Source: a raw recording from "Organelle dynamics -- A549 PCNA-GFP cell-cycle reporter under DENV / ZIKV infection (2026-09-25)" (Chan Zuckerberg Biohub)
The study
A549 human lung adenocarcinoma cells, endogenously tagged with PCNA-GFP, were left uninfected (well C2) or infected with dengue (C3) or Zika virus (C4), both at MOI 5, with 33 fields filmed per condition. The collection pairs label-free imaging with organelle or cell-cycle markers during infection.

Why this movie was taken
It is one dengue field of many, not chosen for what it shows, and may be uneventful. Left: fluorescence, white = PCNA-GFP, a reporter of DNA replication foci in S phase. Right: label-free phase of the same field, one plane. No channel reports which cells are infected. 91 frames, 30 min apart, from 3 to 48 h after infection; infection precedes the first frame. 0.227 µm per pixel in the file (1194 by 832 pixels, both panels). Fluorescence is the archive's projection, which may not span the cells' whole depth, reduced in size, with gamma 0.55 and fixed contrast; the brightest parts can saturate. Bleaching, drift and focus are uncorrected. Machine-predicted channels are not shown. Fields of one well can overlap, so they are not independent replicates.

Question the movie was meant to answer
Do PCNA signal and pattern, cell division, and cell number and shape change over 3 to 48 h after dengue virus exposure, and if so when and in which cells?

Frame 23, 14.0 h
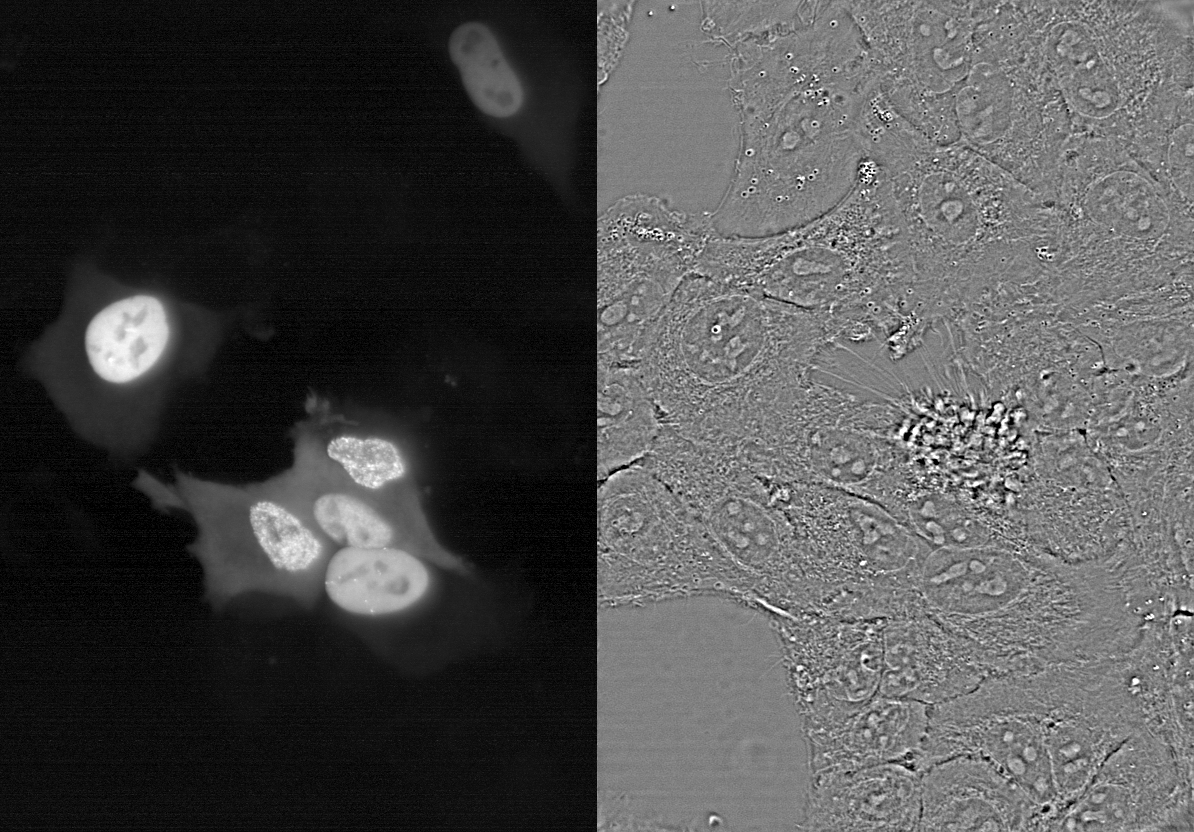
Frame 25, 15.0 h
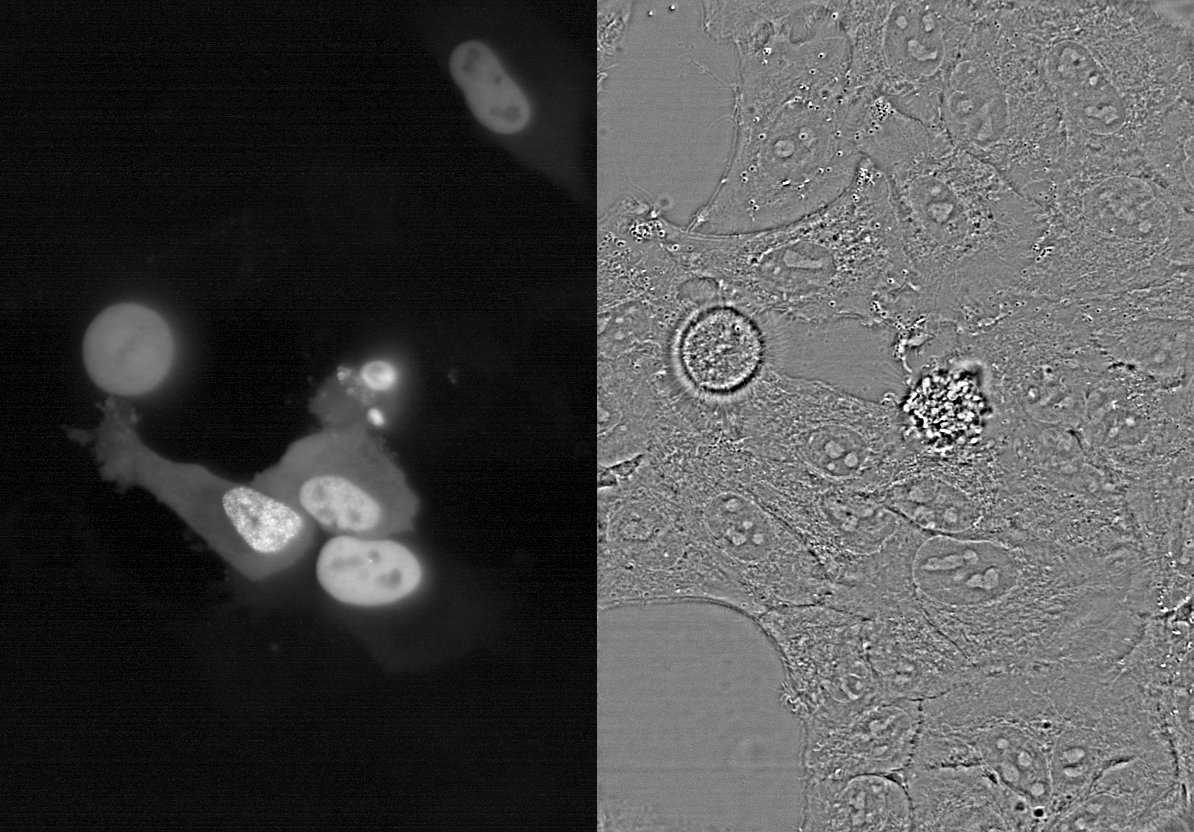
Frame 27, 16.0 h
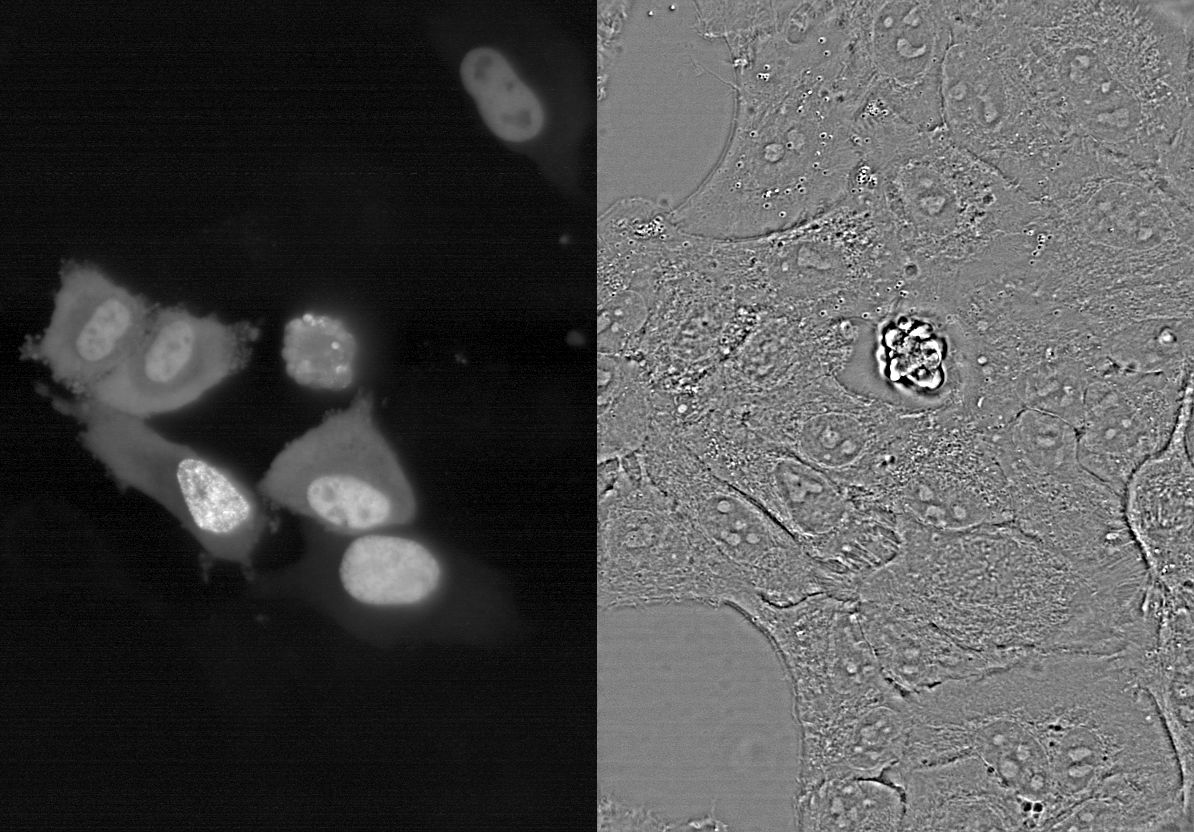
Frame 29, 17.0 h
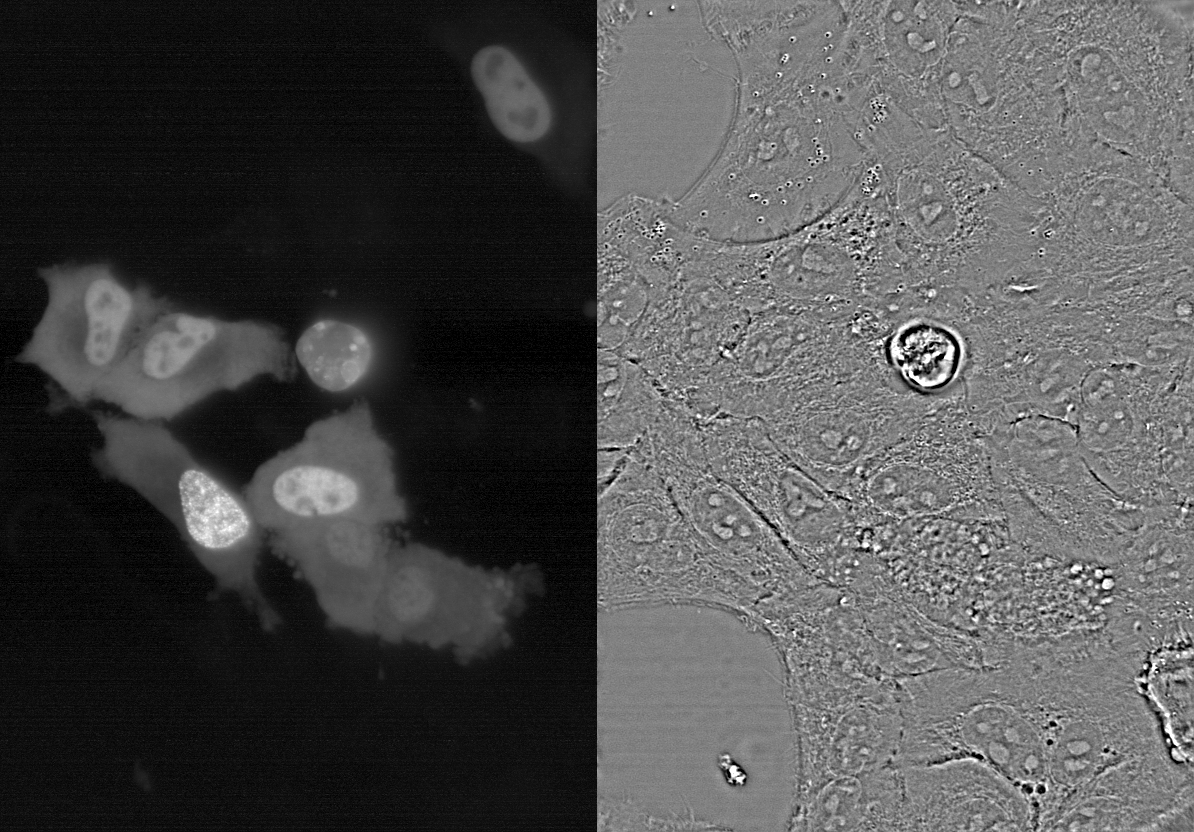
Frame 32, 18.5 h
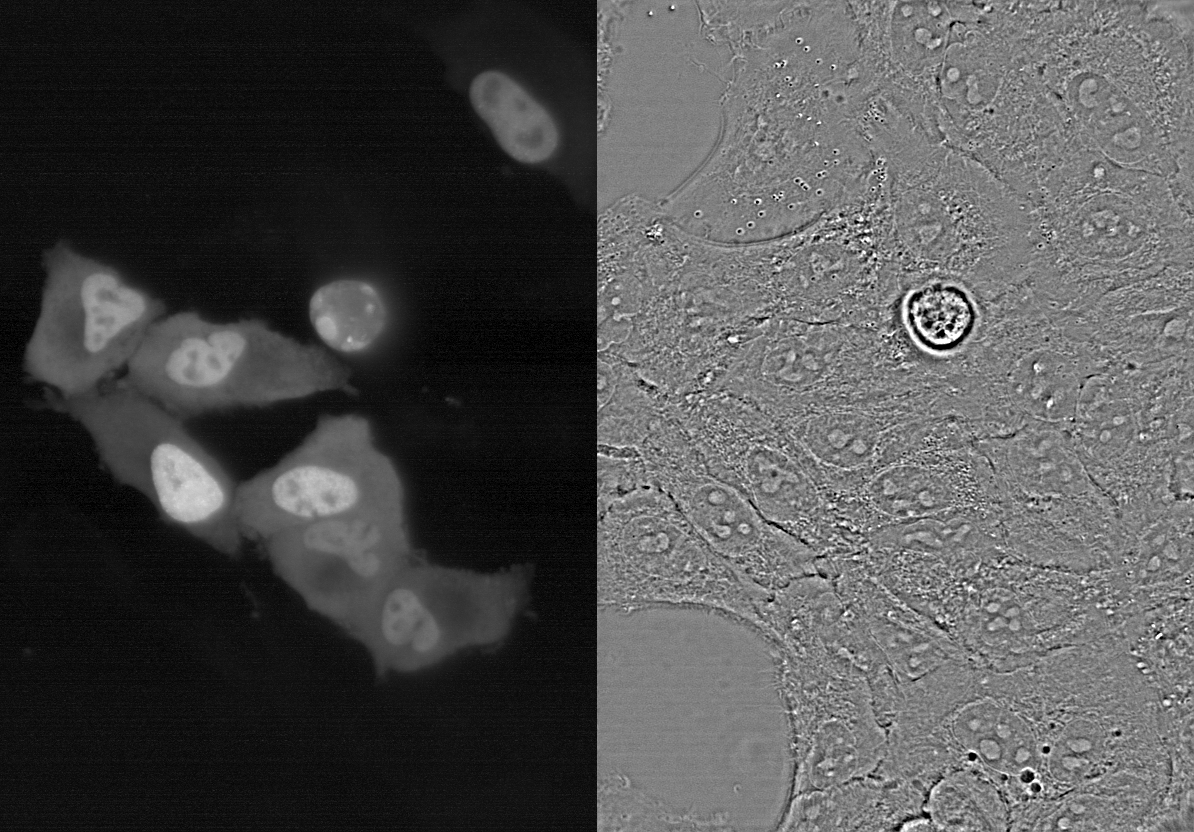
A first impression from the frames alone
PCNA leaves replication foci partway through S phase, partly returns, and all four such cells later die. Seen: the triangular nucleus goes from dense foci to nearly smooth between 11 and 12 h, regains fine grain by 13.5 h and collapses by 14 h. One first-pair daughter turns smooth by 14 h and refocuses by 19.5 h. The other turns smooth at 17.5-18.5 h and collapses at 21 h. The upper-right nucleus gains foci at 19 h, softens, regains them at 22 h, is smooth from 25 h and dies near 30 h. Neighbouring nuclei stay sharp at the same times, so a global focus change is unlikely. None passes through the coarse late-S clumps shown by the three cells that did divide. Inference: reversible, nucleus-wide clamp unloading or a halt in origin firing (checkpoint activation, nucleotide shortage or translation stress), rather than normal S-phase exit. The first case dies at 14 h, early for dengue killing, so inherited replication stress is a serious alternative.

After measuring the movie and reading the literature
Infected-well cells abandon DNA copying, then die
In wells given dengue or Zika virus, 8 of 16 cells followed through DNA copying lost the bright spots that mark it before the normal final stage and then died, four of them after the spots had come back for a time, whereas all 16 cells followed in the uninfected well reached the final stage.

Three tests this reading needs could not be run: EdU for DNA synthesis, viral antigen per cell, and replicate wells. Infection, arrest and cause are therefore inferences; what follows is about PCNA pattern and fate.

PCNA-GFP normally forms fine foci, then coarse clumps in late S, then becomes smooth in G2. In two uninfected movies, 16 of 16 nuclei followed to late S showed the clumps. Three nuclei in the main dengue field did so and divided.

Four others in that field did not. The triangular nucleus fell from 12.5% focus contrast at 11 h to 3.9% at 13 h, regained foci for one frame, and the cell collapsed. One first-division daughter kept foci for 2.5 h, was smooth for over 5 h, re-formed weaker foci at 19.5-22 h, and died by 23 h. Its sister went smooth at 18.5 h and fragmented at 21 h. The upper-right nucleus gained, softened, regained and lost foci between 19 and 26 h, and died near 30 h. Blurring the focus-rich frames enough to erase foci would have softened nuclear edges more than observed in 4 of 4, and phase stays sharp. The projection may not span full depth, so foci outside it are not formally excluded. The first reader's description stands.

It repeats: S phase was abandoned in 6 of 13 dengue nuclei (2 of 6 outside the main movie), 2 of 3 Zika and 0 of 16 uninfected. Scoring was by eye and unblinded, sisters are not independent, and each condition is one well, so the association is suggestive. All eight died. Foci returned for hours in three, all in dengue fields.

Evidence against an infection-specific, replication-specific event: one control nucleus dipped to 6% for about an hour before recovering and finishing S; the first loss came at 11.5 h, early for dengue effects; two daughters without foci died too; and four of the eight, including both Zika nuclei, lost foci within about three hours of death. In the other four the first loss came about 9-19 h before death, which mere dying explains poorly.

Translation shutdown is one possible cause: dengue and Zika induce eIF2alpha phosphorylation in A549 after 12 h, though translation arrest was seen only with dengue there. Checkpoint activation or nucleotide shortage fits equally. The nearest opened paper shows low hydroxyurea erasing mid/late PCNA patterns in cells that still finish S. Viral S arrest is known elsewhere (abstract). Left as new, after ten searches, is reversible loss of replication foci in single flavivirus-exposed cells that later die.

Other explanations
1. Pre-death collapse alone (about 20%). For: both Zika nuclei (0.5-1 h before death), the left daughter (about 3 h) and the triangular cell (2.5 h, with its one-frame regain just before collapse). Against: in 4 of 8 (upper daughter, upper-right, C_3_0002 no. 46, C_3_0366 no. 5) the first loss precedes death by about 9-19 h, and three of these regained foci for hours.
2. Inherited replication stress, phototoxicity or a well effect unrelated to virus (about 15-20%). For: first case at 11.5 h; two of four are sisters; one well per condition; one uninfected nucleus (C_2_0295 no. 60) dips 17 -> 6% at f80-81. Against: that nucleus kept some foci, recovered to 18%, made late clumps and exited S; 16 of 16 controls reached late clumps.
3. Normal S exit to G2: unlikely; foci lasted 2.5-7 h in the three nuclei whose S entry was filmed in the main field (about 14-15 h where measured in controls), no terminal clumps, and foci returned without mitosis.
4. Focus, projection depth, saturation, bleaching (<5%): blur test fails in 4 of 4, phase stays sharp, neighbours keep foci. A partial-depth projection could still miss foci above or below; only z-stacks exclude that.
5. Slow synthesis with foci too weak to resolve: open.

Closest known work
Nearest opened: PMC3447815 (passages): live endogenous PCNA in HeLa; low-dose hydroxyurea removes mid/late-S patterns and more than doubles S. Same: live PCNA readout, late pattern lost. Differs: a drug; small foci persist and cells finish S. Left as new: nucleus-wide loss and hours-later return in flavivirus-exposed cells that then die.
- PMC10653888 (opened, passages): DENV4 and ZIKV in A549 cause PKR-dependent eIF2alpha phosphorylation after 12 h, peak 24 h; translation arrest with DENV4 only. Same cell line and similar timing; no DNA replication readout in the passages read.
- PMC9093132 (opened, passages): ZIKV in neural progenitors causes DNA damage without Chk1/Chk2 activation and unscheduled mitosis; a different failure.
- PMC9937006 (abstract only): coronavirus-induced DNA damage response and S-phase arrest; same kind, different virus, not single-cell PCNA.
- PMC7619400 (abstract only): checkpoint prevents PCNA/RFC depletion; mechanism lead only.
- PMC8265652 (abstract only): Zika triggers the unfolded protein response in A549.

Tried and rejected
- Automatic tracking split or swapped touching nuclei, so main-movie traces used hand waypoints; other tracks were checked as strips.
- Frame-18 dimming as the cause: real dip, but whole-field phase sharpness is flat (16.4-16.8 through 13.5 h) and foci stay lost after brightness returns.
- Raw edge sharpness as a focus control: inflated by peripheral foci, so replaced by a blur simulation, which rejects defocus in 4 of 4.
- Possible control counterexamples in sparse frames were checked frame by frame: all passed late clumps first. The C_3_0366 right nucleus finished S and divided.
- Synchronous loss, expected from a medium or lamp event: not seen.

